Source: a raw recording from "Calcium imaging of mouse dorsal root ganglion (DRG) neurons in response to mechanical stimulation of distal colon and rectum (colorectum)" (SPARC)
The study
The authors image dorsal root ganglia (DRG) still connected to the colorectum ex vivo, to characterise how colorectal sensory neurons respond to mechanical and chemical stimuli and where they lie.

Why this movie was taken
It is one of many recordings covering T12 to S1 ganglia; this one is an S1 DRG from a female mouse, 18.2 weeks, saline group. VGLUT2 sensory neurons express GCaMP6f (brighter when calcium rises); widefield. The stimulus, read from the file name, is mucosal shear (fluid flow along the colorectal lining; 20-30 ml/min in the study). Onset times are not recorded. Top: fluorescence as deposited, reduced in size. Bottom: same field, aligned, each spot's rise over baseline relative to its surroundings (black none, white 4%), lightly smoothed in space and time. It hides field-wide changes; focus shifts, movement or debris can light it up, and rings or crescents when tissue shifts are probably dust. 175 frames, 0 to about 35 s (timed from this mouse's other recordings), one in 12 of 2100 kept, so brief events can be missed. Scale unknown. Only a small share of the neurons serve the colon; the recording was not chosen for its content and may be uneventful.

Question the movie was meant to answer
Do any neurons in this ganglion change calcium during mucosal shear, and if so which and when?

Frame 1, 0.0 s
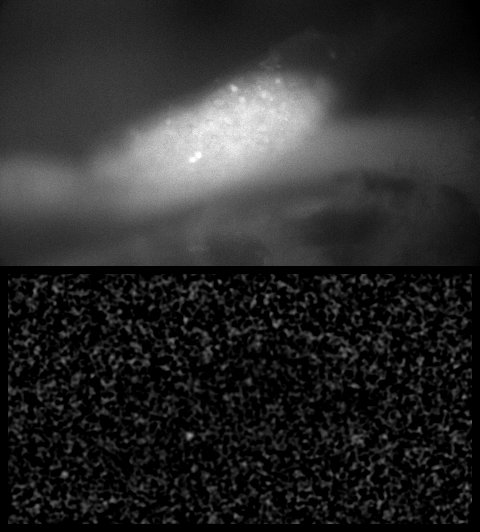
The S1 dorsal root ganglion holds the cell bodies of sensory neurons, each sending one axon branch to the periphery and another to the spinal cord. Here the ganglion is a spindle-shaped swelling continuous at both ends with paler tissue, probably its nerve and root. From other work, sacral afferents reach the distal colorectum largely through the pelvic nerve, and some endings respond to fluid shearing the mucosa. Deformation opens mechanosensitive channels, spikes travel to the ganglion, and if they invade the soma, voltage-gated channels admit calcium that brightens GCaMP6f. Mucosal shear therefore tests which VGLUT2 somata, if any, belong to such afferents.

At this moment the ganglion looks largely quiet. Many somata are faintly visible within a diffuse glow, which includes light from out-of-focus cells. A close pair toward one flank and several somata along the opposite margin stand out, but steady brightness may reflect high GCaMP6f expression, high resting calcium or poor cell health rather than firing. The rise map shows mostly fine noise across ganglion and background alike. One weak spot lies near the bright pair without clearly matching either cell, so it is not yet evidence of a response. Whether flow has begun is unknown.

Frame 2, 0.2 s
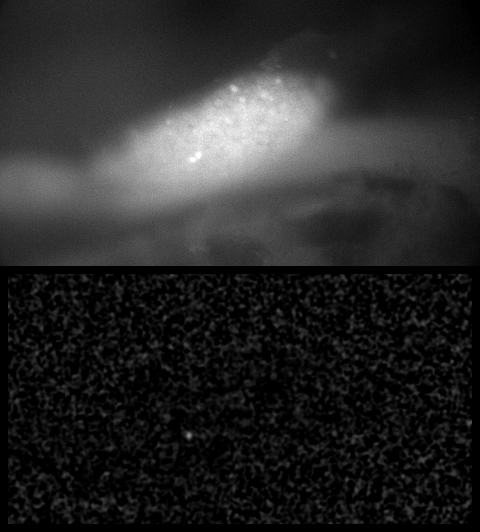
One small neuron beside the bright pair probably still holds some calcium from spikes fired at or before the start. The compact rise stays in one place from the first frame to 0.2 s while weakening, which suits the falling side of a transient. It is narrower than either bright cell and centred more than a soma width from the nearer one, so it is a separate, dimmer neighbour rather than a shifted edge of the pair. In DRG somata GCaMP6f takes 1 to 2 s to return to baseline after spikes (PMC6513768), so a signal lasting 0.2 s needs no firing within this interval. The smoothing in time, however, means these two frames are not fully independent.

The rest of the ganglion shows no cell-sized rise. Since the spot was already present in the first frame, this interval contains no onset that could be tied to shear; spontaneous activity is equally possible.

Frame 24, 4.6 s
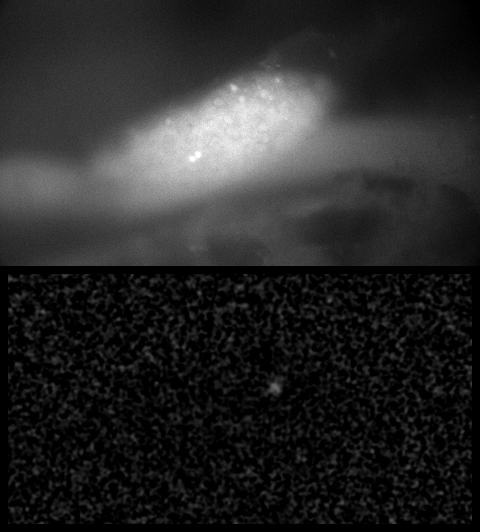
A third patch of the ganglion, deep in the end opposite the bright pair, now probably has a neuron whose calcium is climbing. Its fluorescence starts up at about 3 s, has done most of its climb by 4.0 s and is near a plateau at 4.6 s. The soft outline suits a soma below the focal plane, and growth over a second or more fits repeated spikes adding calcium faster than the cell clears it.

Two compact neurons fired first. The one beside the bright pair let its initial signal decay until about 0.4 s, fired again to a peak near 1.0 s and had almost recovered by 1.8 s. A second, close to the new patch but distinct from it, rose from about 1.4 s, peaked at 2.2 s and was gone by about 3 s. Both recoveries match the 1 to 2 s that GCaMP6f takes in DRG somata (PMC6513768).

At about 4.4 s the whole field jolts by a fraction of a soma width. The same jolt occurs at the same time in this mouse's other shear recording, so it probably marks flow reaching the colorectum. If so, all three neurons began firing without shear, which points to ongoing activity.

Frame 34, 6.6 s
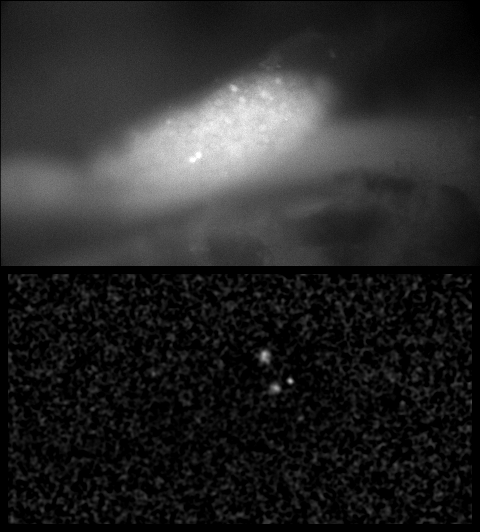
Three neurons in the end of the ganglion opposite the bright pair now probably hold raised calcium together. The deep patch keeps the plateau it reached before 5 s, which favours repeated firing, or slow clearance after a burst, over a single spike. A soma among the bright cells at the margin was flat until about 5.0 s, then climbs steeply to a peak near 6.4 s; its rise is as wide as the neighbouring somata, so a neuronal source is convincing. The third is the compact neuron that flashed at 2.2 s: it rises again from about 5.6 s in exactly the same place.

The marginal soma starts 0.6 to 1 s after the field jolted, and the patches that dimmed with that jolt stay dim, as if the tissue were now held in a new position by flow. Its timing therefore fits recruitment by shear better than that of the other two, which had been active before the jolt. The delay could be flow reaching its ending, or a high threshold. With one onset, coincident spontaneous firing remains possible. A tissue shift alone cannot explain a rise that builds over more than a second in one soma while most of the ganglion stays quiet.

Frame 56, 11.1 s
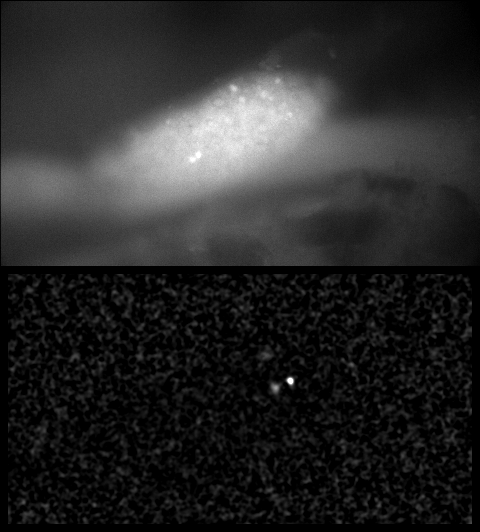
The three neurons at the end opposite the bright pair are now diverging: one fires in strong bursts, one holds a steady plateau and one is partly recovering. The compact neuron climbs to the top of the map's range by 7.4 s and stays raised through 11.1 s, but its signal dips near 8.6 and 10.4 s and recovers each time, as repeated bursts would make it do. It now also shows as a bright point in the raw fluorescence. The deep patch is almost flat, which suits steady firing at rates where single GCaMP6f transients merge. The marginal soma falls to roughly half its peak. That decline over several seconds is much slower than the 1 to 2 s GCaMP6f needs after spikes stop in DRG somata (PMC6513768), so firing has probably slackened rather than ended.

The neuron beside the bright pair, the same one active at the start, fires at 7.2 s and again at 8.6 s, with recovery nearly complete by about 10 s. Such paired transients suggest intermittent bursts.

Slowly and rapidly adapting afferents under steady flow could differ this way, but two of these cells also fired before the probable flow onset, so independent ongoing firing remains a good explanation.

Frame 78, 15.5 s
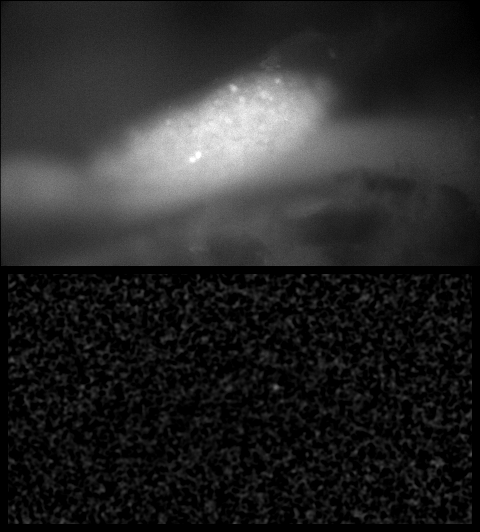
The active neurons are returning toward baseline, each at its own pace, so firing has probably slackened or stopped while the cells clear their calcium. The compact neuron stays high through 11.9 s, falls steeply by 12.5 s and is lost in the noise by 13.3 s; its point in the raw fluorescence has gone too. A fall this quick fits GCaMP6f decay after spiking ends fairly abruptly. The deep patch instead holds its plateau until about 13.7 s and then loses roughly half its signal by 15.5 s, which suggests dwindling firing or slower calcium clearance.

The marginal soma keeps a modest rise until about 14 s and is nearly recovered at 15.1 s. The neuron beside the bright pair fires two more transients, peaking at 12.9 and 13.7 s, which supports intermittent bursting.

The tissue stays in the position it took at the jolt, so flow has probably not stopped. Adaptation to continuing flow could then explain the shared decline, but the staggered endings and the separate bursts leave spontaneous activity open.

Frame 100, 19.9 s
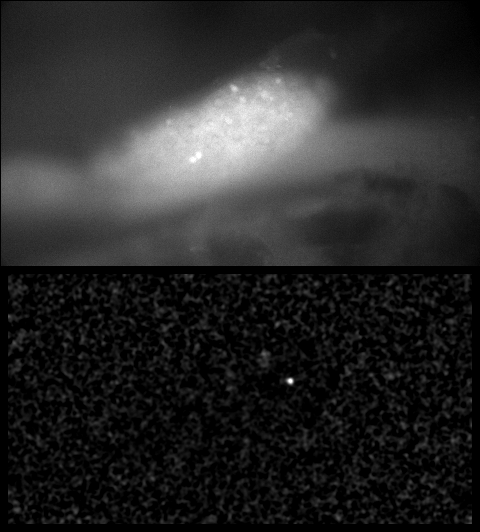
The compact neuron at the end opposite the bright pair is firing again, in flashes of growing size. A small one comes at 16.7 s, a clearer one at 18.9 s and a burst close to the top of the map's range near 19.7 s. All three sit where the long activity before 12 s was, so this is the same cell, recovered and still excitable. Each climb within a few tenths of a second fits spikes opening voltage-gated calcium channels in the soma, and the partial fall between the last two lets their calcium add up.

A weaker, broader rise in the marginal soma returns from about 15.7 s, is clearest near 17.7 s, sinks to almost nothing at 19.1 s and is back by 19.9 s, so that cell is probably firing in shorter, sparser episodes. The deep patch falls to a trace by about 16.3 s and to baseline by about 19 s, so that cell appears to have finished clearing its calcium.

The near-coincident rises at 19.9 s could reflect shared drive from fluctuating flow. The marginal cell falls while the compact one flashes at 18.9 s, which argues for independent bursting.

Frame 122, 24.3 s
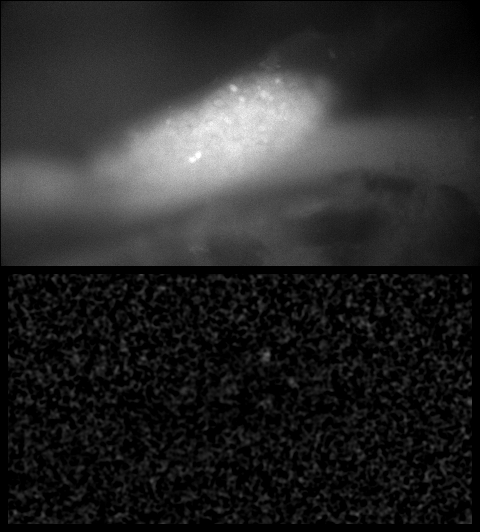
The compact neuron probably fired only a short burst, because its calcium falls from near the top of the map's range to a faint trace within 0.8 s and is lost by 21.3 s. That recovery matches GCaMP6f decay in DRG somata after a few spikes (PMC6513768), unlike the same cell's earlier activity lasting several seconds. It fires again, weakly, from 23.7 s and is still slightly raised at 24.3 s.

The marginal soma keeps its modest rise through about 20.9 s and is at baseline by 22.3 s. It shows a brief weak rise near 23 s and is clearly up again at 24.3 s, so it probably fires intermittently. Its return soon after the compact neuron's would fit shared drive, but its weak rise at 23 s came while the compact neuron was silent.

A patch midway along the ganglion rises softly in two steps, near 20.5 and 22.3 s, and fades by about 24 s. It is no firm new neuron: the rise is under 2%, and this patch also brightens and dims with tissue position in the other shear recording. If it is a cell, its overlap with the others is only brief, which suits independent firing as well as staggered shear responses.

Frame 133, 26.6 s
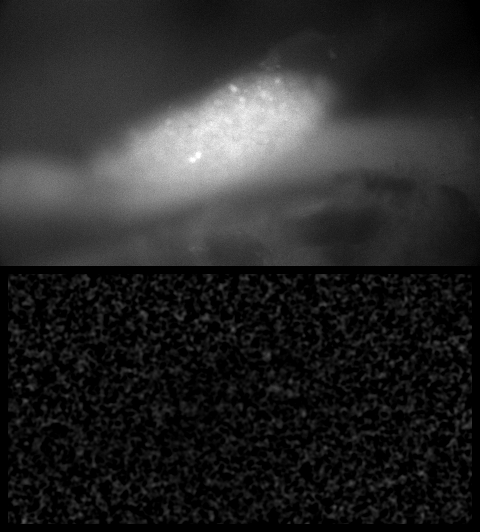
The compact neuron at the end opposite the bright pair fires another short episode. Its signal, weak at 24.5 s, builds to a first peak near 25.1 s and a second near 25.9 s, then falls to the edge of detection at 26.6 s. The rise always returns to the same place, which rules out drifting debris. Its fall by half within about 0.6 s is ordinary for GCaMP6f in a DRG soma, which returns to baseline within 1 to 2 s after a spike (PMC6513768), so a few spikes per peak explain it. The source is narrower than the bright somata, so it may be a small neuron or the in-focus part of one.

The broader marginal soma behaves differently: its modest rise is strongest near 24.9 s, sags by 25.9 s and is weakly present to 26.6 s, as a soma firing sparsely would show. It sags while the compact neuron reaches its second peak, which weakens the case for a shared drive. In the deep patch a faint, soft rise begins at about 25.7 s.

The field starts to move again at about 26.4 s. The deep cell's rise begins slightly earlier, so movement alone does not explain its start.

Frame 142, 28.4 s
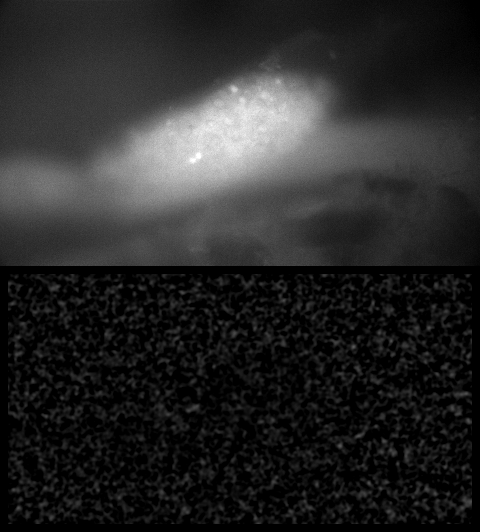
The deep neuron in the end opposite the bright pair probably fires weakly again while the marginal soma falls silent. The deep patch's soft rise is strongest near 26.8 s, at about half its earlier plateau or a little more, and lasts until about 28.2 s before sinking. It has the same place and rounded shape as before, so it is probably renewed activity, although tissue movement now adds uncertainty. The marginal soma loses the last of its rise by about 27.6 s. The compact neuron does not return.

The tissue shifts from about 26.4 s, and this gives the best clue to the stimulus. An elongated rise beside the bright pair and another midway along the ganglion appear with the shift; both places were also raised before the jolt at 4.4 s and dark in between. They are moving tissue edges, not bursts. The tissue is thus returning toward its first state, and in this mouse's other shear recording the same change comes at nearly the same time. Flow probably ended here, after about 22 s.

The marginal soma's recovery would then coincide with the end of flow, while the deep neuron's renewed rise would not need flow at all.

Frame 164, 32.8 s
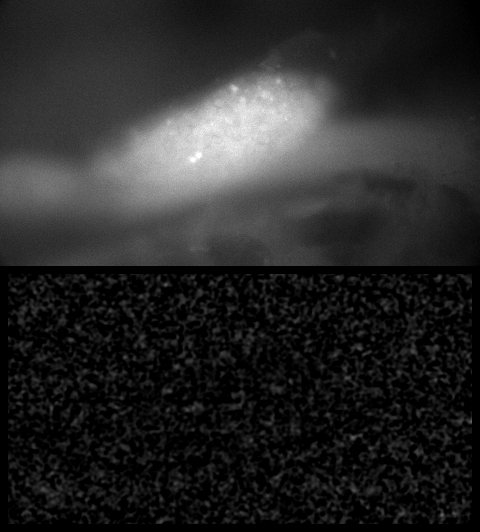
The ganglion is mostly quiet, so most VGLUT2 neurons are probably silent or firing too sparsely to register. The compact neuron in the end opposite the bright pair fires one small transient: absent at 29.2 s, it peaks at about 29.8 s and is gone by 30.6 s. It lies exactly where its earlier flashes did and recovers within a second, as a few spikes would make it do, so the same cell remains active after flow has probably stopped.

Two weaker rises follow. The marginal soma is barely raised between about 31.2 and 32.2 s, too faint and small to count as a firm response. The deep patch lifts softly from about 31.6 s, peaks near 32.2 s and is still slightly up at 32.8 s, which could be more sparse firing in that cell.

The elongated rise beside the bright pair persists, as do streaks along tissue outside the ganglion, where there are no sensory somata. The tissue finished moving at about 30 s and is now still, so these are edges held in a new position rather than calcium.

No group of neurons is recruited, and what fires here does so without evident flow.

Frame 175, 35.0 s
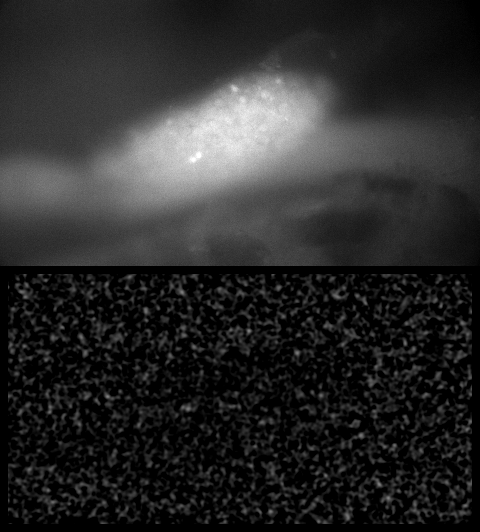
The compact neuron at the end opposite the bright pair fires one last short burst before the recording closes. It rises from 32.8 s, peaks at about 33.4 s and is lost by 34.2 s, again in its fixed place. This fast rise and slower fall suit a few spikes followed by GCaMP6f decay. The deep patch keeps a weak rise until about 33.6 s; no other soma joins in.

The weak rise beside the bright pair persists to 35.0 s, as does a streak outside the ganglion; both are edges of tissue left in its new position. Coarser noise everywhere at 35.0 s probably reflects less smoothing at the recording's end.

Over the whole movie four neurons show convincing calcium rises. The compact neuron fires before, during and after the probable flow period of about 4.4 to 26.4 s, the deep neuron starts before it, and the neuron beside the bright pair fires before and early in it. Only the marginal soma has its clear activity confined to that period, so it is the best candidate for a shear response. In this mouse's other shear recording, a soma in the same place is already active at the start and does not follow the flow times, so the case remains unproven.

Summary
S1 DRG somata report firing in their peripheral axons only if spikes invade the cell body, where voltage-gated channels admit calcium and GCaMP6f brightens. Most VGLUT2 neurons here showed no detectable rise; four did. A small neuron beside the bright pair was active at the start and fired at 1.0, 7.2, 8.6, 12.9 and 13.7 s, then fell silent. At the opposite end, a compact neuron flashed at 2.2 s, fired in strong bursts from about 5.6 to 12 s, and flashed again near 16.7, 18.9, 19.7, 24, 25 to 26, 29.8 and 33.4 s, always in the same place. A deep neuron climbed from about 3 s, held a plateau to about 13.7 s, recovered by about 19 s and rose weakly near 27 and 32 s. A marginal soma rose from about 5.0 s, peaked at 6.4 s, then fluctuated at a lower level until about 27 s. A midway patch, briefly raised near 20 to 23 s, may be tissue displacement, and the late elongated signal beside the bright pair very probably is.

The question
The movie answers this partly. Four neurons changed calcium, at the times above. Flow onset is unrecorded, but the tissue shifts at about 4.4 s and moves back toward its first state from about 26.4 s, and this mouse's other shear recording shows shifts at the same times, so flow probably ran between them. On that reading the compact neuron, the deep neuron and the one beside the bright pair all began firing before flow. All three sites are also active in this mouse's distension recording, and earlier work found no S1 afferents responding to both shear and distension (PMC6513768). Ongoing activity therefore explains them best, though flow may have boosted the compact neuron's early bursts. The marginal soma, rising within a second of the shift and recovering as it reversed, is the best candidate for a shear response. A soma in the same place did not follow the flow times in the other shear recording, so this is unproven.

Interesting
1. The compact and deep neurons lie about two soma widths apart and overlap in activity for several seconds. They could be neighbours coupled through satellite glia, cells with a shared input, or independent. Coupling is the weaker guess: dye passed from no neuron to other cells in DRG of 3-month-old mice and appeared only from 8 months (PMC9916822). Gap-junction block and retrograde tracing from the colorectum would separate these.

2. The compact neuron keeps firing after its long burst at irregular intervals of about 1 to 4 s, even after the probable end of flow. That suggests intrinsic or ongoing receptive-field activity rather than a flow response. That this is one cell is well supported; the cause is a guess. Long recordings without stimulus, before and after blocking conduction in the pelvic nerve, would test it.

3. Calcium falls within about a second in the compact neuron and the one beside the bright pair, which is normal for GCaMP6f in DRG somata, but over several seconds in the deep and marginal cells. Different firing patterns, different clearance or soma size could cause this. The difference is clear; its cause is not. Nerve stimulation with known spike numbers, and repeated shear with logged valve times, would distinguish these.

